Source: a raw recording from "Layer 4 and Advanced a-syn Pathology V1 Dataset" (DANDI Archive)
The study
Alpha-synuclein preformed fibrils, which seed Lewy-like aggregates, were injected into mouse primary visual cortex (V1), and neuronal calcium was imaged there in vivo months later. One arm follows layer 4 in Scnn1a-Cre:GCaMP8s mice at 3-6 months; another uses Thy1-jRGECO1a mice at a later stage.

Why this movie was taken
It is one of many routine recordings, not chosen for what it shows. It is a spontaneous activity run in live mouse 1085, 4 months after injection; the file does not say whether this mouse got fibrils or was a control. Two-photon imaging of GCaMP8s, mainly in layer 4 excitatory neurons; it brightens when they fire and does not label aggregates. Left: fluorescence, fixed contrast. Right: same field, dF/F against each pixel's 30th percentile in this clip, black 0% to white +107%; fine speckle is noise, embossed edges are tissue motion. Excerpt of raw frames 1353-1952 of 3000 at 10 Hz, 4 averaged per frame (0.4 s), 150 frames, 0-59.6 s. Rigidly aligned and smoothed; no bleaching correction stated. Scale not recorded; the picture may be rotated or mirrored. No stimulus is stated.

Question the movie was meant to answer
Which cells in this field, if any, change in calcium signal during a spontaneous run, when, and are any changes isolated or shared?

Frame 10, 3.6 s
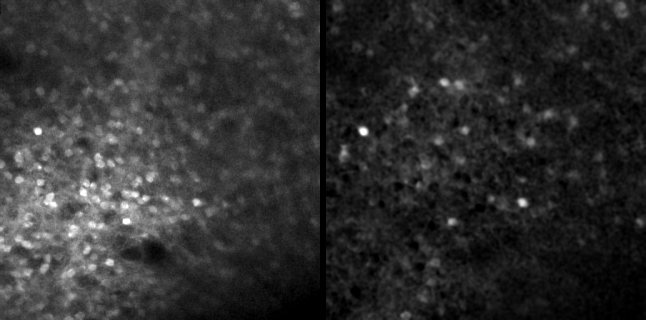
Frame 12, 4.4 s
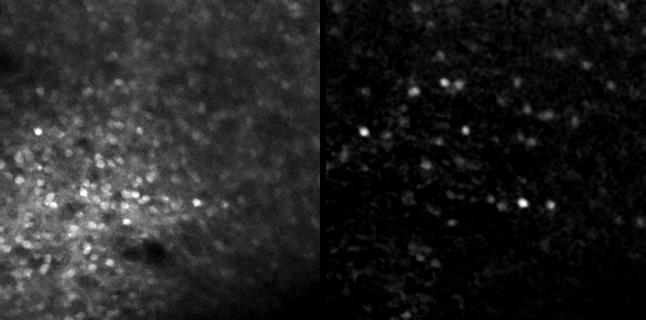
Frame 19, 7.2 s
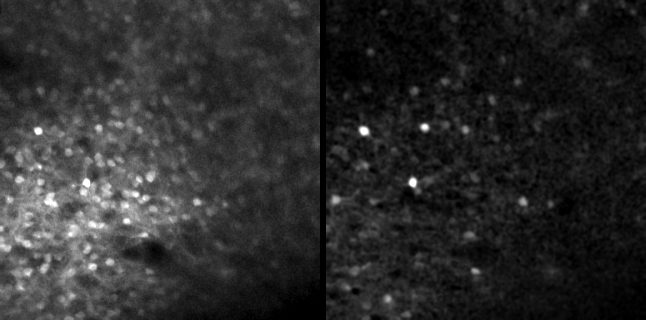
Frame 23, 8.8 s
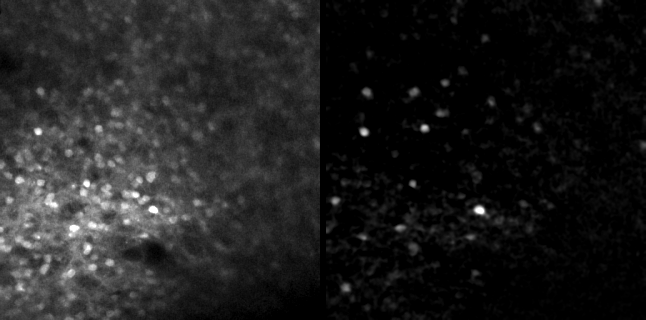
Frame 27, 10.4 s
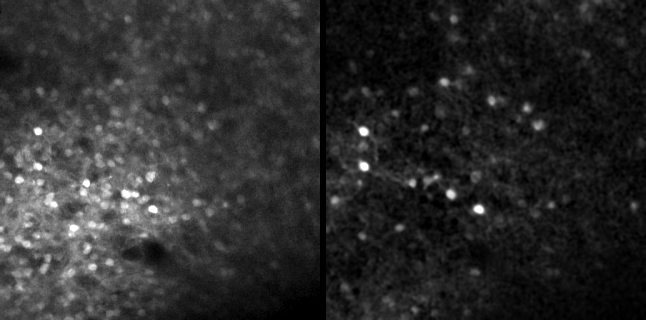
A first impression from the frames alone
Two separated layer 4 neurons fire together again and again. Seen: both somata brighten near 3.2, 11.2-11.6, 25.2, 50.8-52.4 and 56.4 s, while most cells between them stay dark. The notes give a neuropil-corrected correlation of 0.89, above the time-shifted controls. Known: layer 4 cells share thalamic input and excite one another, and recurring ensembles are reported in mouse V1. Inference: the pair shares an input or belongs to a recurring ensemble. The pair was picked afterwards from about five events. Its gaps range from about 5 to 26 s, so a simple rhythm is unlikely.

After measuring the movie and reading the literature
Two separated V1 cells repeatedly brighten together
In one minute of spontaneous activity, two separate cells in mouse visual cortex brightened together five times while the cells between them mostly stayed dark; this is borderline against chance after searching all pairs, and it resembles the group activity already described in this brain area.

The tests that would settle this finding could not be run: the other 2,400 raw frames, a z-stack, behaviour and treatment were not supplied. The strongest result against it is that the plain correlation is not above the best pair expected by chance in the whole field (search-wide p = 0.62).

What is seen is clear. Cell A lies just above the vessel and cell B about 49 px away. They brighten together in 5 of 5 named events, at 3.2, 11.2, 25.2, 51.4 and 56.4 s, with no lag at 0.4 s resolution. A strict detector matches 4 of A's 6 rises to 4 of B's 5; each cell also rises once alone. All 7 active cells between them rise in at most one event. B touches another bright soma, whose activity is unrelated (r = -0.11).

They look like two neurons. A's dendrite runs toward B but fades before it, B is soma-sized, and their relative brightness changes between events. No z-stack confirms this.

Could processing have produced it? Rigid alignment, smoothing and averaging four frames do not copy a signal across 49 px, and unclipped pixels still follow B. Averaging does hide lags below 0.4 s, and a 60 s excerpt of a 300 s run leaves five events, chosen afterwards. The rule used to choose the excerpt is not stated.

Is it more than luck? After removing motion and global signal, search-wide p is 0.051 for the traces and 0.026-0.032 for their rises; an earlier 0.01 was too favourable. The better support is held-out: choosing A's best partner in either half gives B, which ranks 1 of 146 in the other half. A was picked from the whole clip, so this is partly circular.

Is the pair special? Six other pairs here are as strong, 52 distant pairs are reliable against 0.4 expected, and all five other movies exceed their null mean, one of them with only 2 pairs. Equally strong pairs occur in 2 of those 5. The named pair was not retested: the six-month movie shows the same region, but neither cell can be recognised.

The cause is untested. Shared input, connection and behaviour all fit; no third cell joins four or more events, so an ensemble around this pair is inferred. Thalamic input is not shown; in layer 4 of barrel cortex ongoing correlations were traced to cortex. Nothing can be said about synuclein. The nearest paper opened describes recurring spontaneous ensembles in layer 2/3 of mouse V1; what is left is one further example, in a recording targeted to layer 4.

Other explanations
1. Chance from searching 10,950 pairs: p_fw 0.62 raw r, 0.051 regressed r, 0.026-0.032 regressed rises; unregressed rises 0 of 500. Event matches alone would be expected in several of 10,950 pairs (my estimate). Against: B ranks 1 of 146 in both held-out directions. About 18%.

2. B is a process or out-of-focus part of A: for, A's dendrite points roughly at B. Against, it fades, B is a filled soma-sized disk, amplitude ratios vary and single events differ. About 4%; no z-stack to settle it.

3. Motion, focus, bleed or clipping: residual shift SD 0.2 px or less; survives regressions and unclipped pixels; no identical consecutive frames. About 2%.

4. Fixed-offset optical ghost: against, of 31 bright-ROI tests only the two A detections and (108,188), at 0.75, exceed 0.6; the 0.75 case was not explained. About 1%.

Versions of the best explanation, not separated: behaviour or arousal (not supplied; 5-PC removal leaves 0.83, against a field-wide state only); thalamic input (in layer 4 barrel cortex correlated ongoing input was traced to cortex; untested here).

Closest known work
Nearest: PMC8376248 (opened, passages). Spontaneous ensembles in mouse V1 by two-photon imaging, tested against shuffles, some lasting weeks. Same: particular cells co-fire repeatedly without a stimulus. Differs: layer 2/3, ensembles not one pair, longer recordings, no synuclein. Left as new: only one more example, in a recording targeted to layer 4.

PMC8643497 (opened, passages): striatal fibrils, S1 layer 2/3; pairwise correlation unchanged when stationary, raised during whisking. Differs: area, layer, group comparison; here the group is unknown.

PMC5027246 (opened, passages): correlated ongoing inputs in layer 4 barrel cortex come from cortex, not thalamus. Differs: intracellular recording, another area.

PMC6971207 (opened, passages): calcium imaging of Scnn1a layer 4 V1 cells under visual stimuli; passages read contain no spontaneous pair analysis.

PMC4338011 (not opened, abstract only): spontaneous pair correlations in mouse V1 rise under anaesthesia.

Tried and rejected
Tests needed but not possible here: the remaining 2,400 raw frames, a z-stack, behaviour, visual tuning, treatment group.

Against the reading: raw r not above the search-wide null; search-wide p in a check too favourable, replaced by a check. The search-wide limit for rises moved between 0.73 and 0.81 with the number of draws and null method.

Tried: fixed-offset ghost; dendrite continuity, bleed, motion, global signal, PCs, clipping; registering 775; testing 788, where region matched but cells were not identifiable, so not counted as a failed replication (the same function gives 0.88 in main). The first split-half test and pair counts included a duplicate ROI of A; a check removes it.

